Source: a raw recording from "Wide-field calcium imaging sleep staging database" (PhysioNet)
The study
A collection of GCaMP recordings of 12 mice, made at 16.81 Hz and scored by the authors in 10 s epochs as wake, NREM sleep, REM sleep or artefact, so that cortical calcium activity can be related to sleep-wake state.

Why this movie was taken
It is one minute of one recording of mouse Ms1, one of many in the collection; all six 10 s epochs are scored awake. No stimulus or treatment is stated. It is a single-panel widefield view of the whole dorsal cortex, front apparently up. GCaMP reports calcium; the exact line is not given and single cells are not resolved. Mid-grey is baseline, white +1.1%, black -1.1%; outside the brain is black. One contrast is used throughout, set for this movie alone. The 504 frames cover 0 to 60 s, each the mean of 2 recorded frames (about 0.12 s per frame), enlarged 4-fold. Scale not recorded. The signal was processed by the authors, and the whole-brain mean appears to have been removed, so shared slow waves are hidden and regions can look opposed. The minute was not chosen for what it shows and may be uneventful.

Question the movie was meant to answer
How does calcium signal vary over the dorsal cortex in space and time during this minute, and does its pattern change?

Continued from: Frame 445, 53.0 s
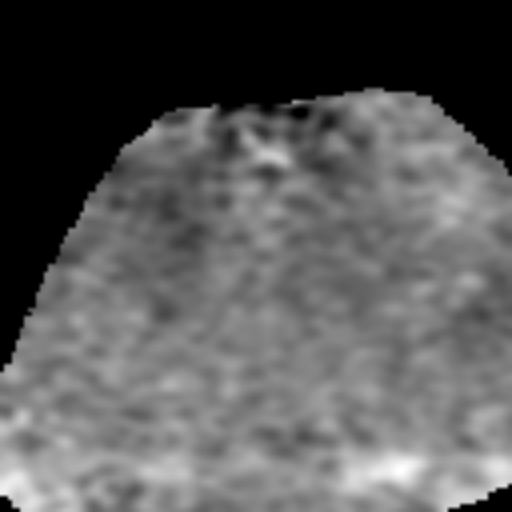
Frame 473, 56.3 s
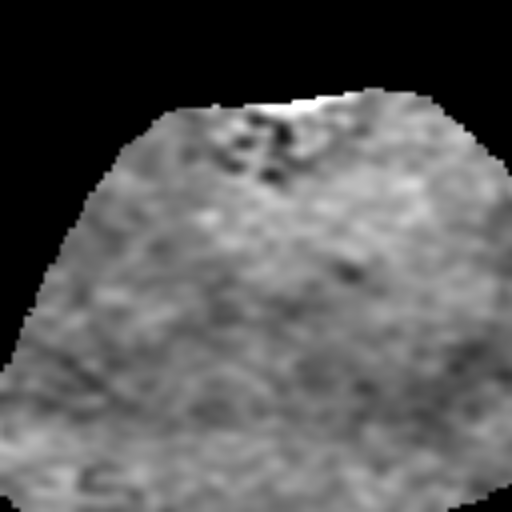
Frontal cortex produces weak, recurring rises, mainly in the hemisphere that led at 31.5 and 38.6 s, and by 56.3 s the activity reaches medial motor areas on both sides. The opposite frontal-to-sensorimotor dip largely lifts by 53.6 s in its frontal part, while sensorimotor cortex there stays slightly low. The leading frontolateral cortex then brightens, with a fainter partner opposite by 54.0 s, nearly levels at 54.6 s, rises again to almost +0.5% at 55.2 s and softens by 55.7 s. Fluctuating motor or arousal drive with a lasting side bias would fit, though no movement is shown.

Sensorimotor cortex dips at 55.2 to 55.7 s, most deeply opposite the leading side and more mildly on the leading side too, and has nearly recovered by 55.9 s. Posterior-lateral cortex opposite is then slightly raised until 56.1 s, flickers low on both sides at 56.3 s as the broad medial rise forms, and so shows no steady posterior decrease; mean removal may exaggerate the flicker.

The bright rear band is gone by 53.6 s, and deep rear deficits do not return with these rises, weakening displacement as their general explanation. However, thin dark lines in one posterior-lateral area and a bright front edge at 56.3 s suggest that vessels or slight motion still contribute.

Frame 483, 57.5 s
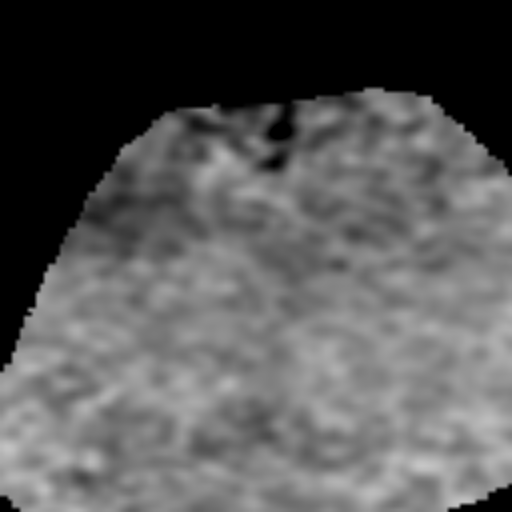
Activity is shared briefly between medial motor areas and central-to-parietal cortex in one hemisphere, before the anterior cortex quiets. The medial frontal rise weakens a little by 56.5 s as a broad patch of about +0.3% forms in the hemisphere that had the thin posterior-lateral dark lines. The patch resumes the slight posterior rise seen there just before 56.3 s, persists at 56.7 s, stops near the midline and largely fades by 56.9 s, when medial frontal cortex is raised again on both sides. Touch or limb feedback could briefly excite the parietal neurons; the midline limit supports a neural source, but rear-margin deficits come and go alongside, so slight displacement probably contributes.

The medial rise then fades. Frontolateral cortex in the hemisphere that had the parietal patch begins to dip by 57.1 s and deepens to about -0.4% at 57.5 s, while the opposite medial frontal cortex becomes patchily low. Reduced local firing is plausible, but the rear margin, especially on the opposite side, turns from neutral to bright over the same 0.4 s. As in earlier frontal drops, displacement or blood therefore remains a strong rival, and the darkening front edge and midline spot point the same way.

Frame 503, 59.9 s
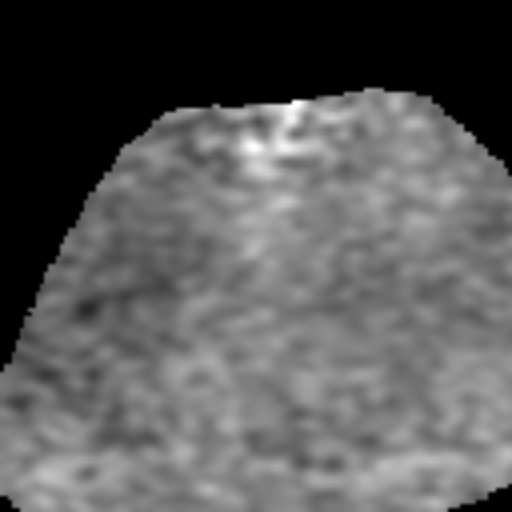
Frontal cortex passes through a wave of reduced activity that overlaps in the two hemispheres, shifts its depth from one to the other and then lifts from front to back. The dip in the hemisphere that had the parietal patch is still about -0.4% at 58.0 s, when the opposite frontal cortex has fallen nearly as far. By 58.3 s the opposite frontal motor cortex is deeper while the first side recovers, and at 58.7 s that deficit stops abruptly at the midline. It weakens by 59.0 s and is largely gone by 59.5 s, leaving this cortex slightly raised at 59.9 s. A midline-limited loss suggests less firing in one hemisphere, perhaps from reduced thalamic drive or more local inhibition, followed by renewed calcium entry.

In the first hemisphere, the low zone moves backward, through sensorimotor cortex at 58.7 to 59.3 s to lateral and posterior-lateral cortex by 59.5 to 59.9 s. This may be activity withdrawing across linked areas, or slow blood inflow. The rear margin is bright from 57.9 s, stays so while frontal cortex is low and fades in the last half second as it recovers, so displacement or blood cannot be excluded. The frontal midline flips from dark to bright, probably vascular. The minute ends in shifting regional patterns, with no change of state visible, although the rear margin has drifted from strongly dark at the start to bright, a slow change more likely optical than neural.

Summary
Cortical neurons take up calcium when they fire, and GCaMP reports this as a regional sum of cell bodies, dendrites and axons. Thalamic input, callosal links and neuromodulators normally shape it.

In this awake mouse, weak, patchy activity alternated with short regional events. Frontal signal fell on both sides at 5.0 s, recovered, and was mildly raised by 7.4 s. Sensorimotor cortex of one hemisphere burst past +1.1% at 16.7 s within about 0.3 s and more than halved by 17.2 s, with a weaker simultaneous rise opposite. The same hemisphere had strong frontolateral rises at 18.9 s (two-sided), 22 and 24 s. Frontal rises at 31.5 and 38.6 s were led by the opposite hemisphere. The first hemisphere's sensorimotor cortex then produced two pulses, from 39.0 to 40.6 s. Anterior cortex of both hemispheres rose at 42.8 and 48.4 s, each time followed within a second by paired central activity. Weak frontal swings, a brief parietal patch at 56.5 s and overlapping frontal dips closed the minute. Movements probably drove the strongest events, but none was recorded here.

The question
Partly answered. Calcium varies most in frontal and sensorimotor cortex, posterior cortex varies less, and patterns usually change within about a second. They range from nearly level (30.4 s) to one-sided (16.7, 38.6, 40.1 s), two-sided frontal (18.9, 42.8, 48.4 s) and paired central (17.2, 24.7, 49.1 s). The pattern therefore changes repeatedly, but I saw no lasting switch of activity state, consistent with continuous wakefulness. One slow change does occur: the rear-margin deficits fade over the minute and end bright, and frontolateral cortex of the burst hemisphere ends lower. Optical drift is the likelier cause at the margin.

Mean removal hides shared waves and may create apparent opposition, so quiet and suppressed regions cannot be told apart. The bright zone of a burst itself shifts the mean by only about 0.1%, however, too little to explain frontal drops of 0.5% or more. Blood or brain displacement probably contributes near the rear margin and frontal midline, and to the frontal drops at 5.0 and 39.8 to 40.2 s. Fluorescence without a calcium sensor can change by about 1% at locomotion onset (PMC12119086), as much as these events. Causes remain unknown without behaviour.

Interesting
1. The two sensorimotor cortices rise together, with no measurable lag, but often unequally (16.7, 40.1, 49.0 s). The paired patches seen after a burst are therefore not late recruitment. The coupling also appears in two other recordings of Ms1. I am confident of the pattern, less of the cause: thalamic, callosal or shared feedback. Test it with limb tracking and callosal silencing.

2. Frontal rises are often followed 0.5 to 1.5 s later by paired central rises (18.9 to 20.2, 24.0 to 24.7, 42.8 to 43.4, 48.4 to 49.0 s). Motor commands followed by limb feedback could do this. Confidence is moderate for this minute and low in general, since only one of two other Ms1 recordings showed the same order. Test it across the collection, with paw video.

3. Frontal swings often mirror rear-margin changes, but not always (38.6, 55.2 s), here and in two other Ms1 recordings. The sharp frontal deficits at 5.0 and 40.1 s recur in nearly the same place elsewhere. Displacement or blood could mimic activity, or movement and arousal could drive both. I am fairly sure of the association, unsure of the cause. Test it with pupil and motion records, reflectance imaging and calcium-insensitive fluorescence.

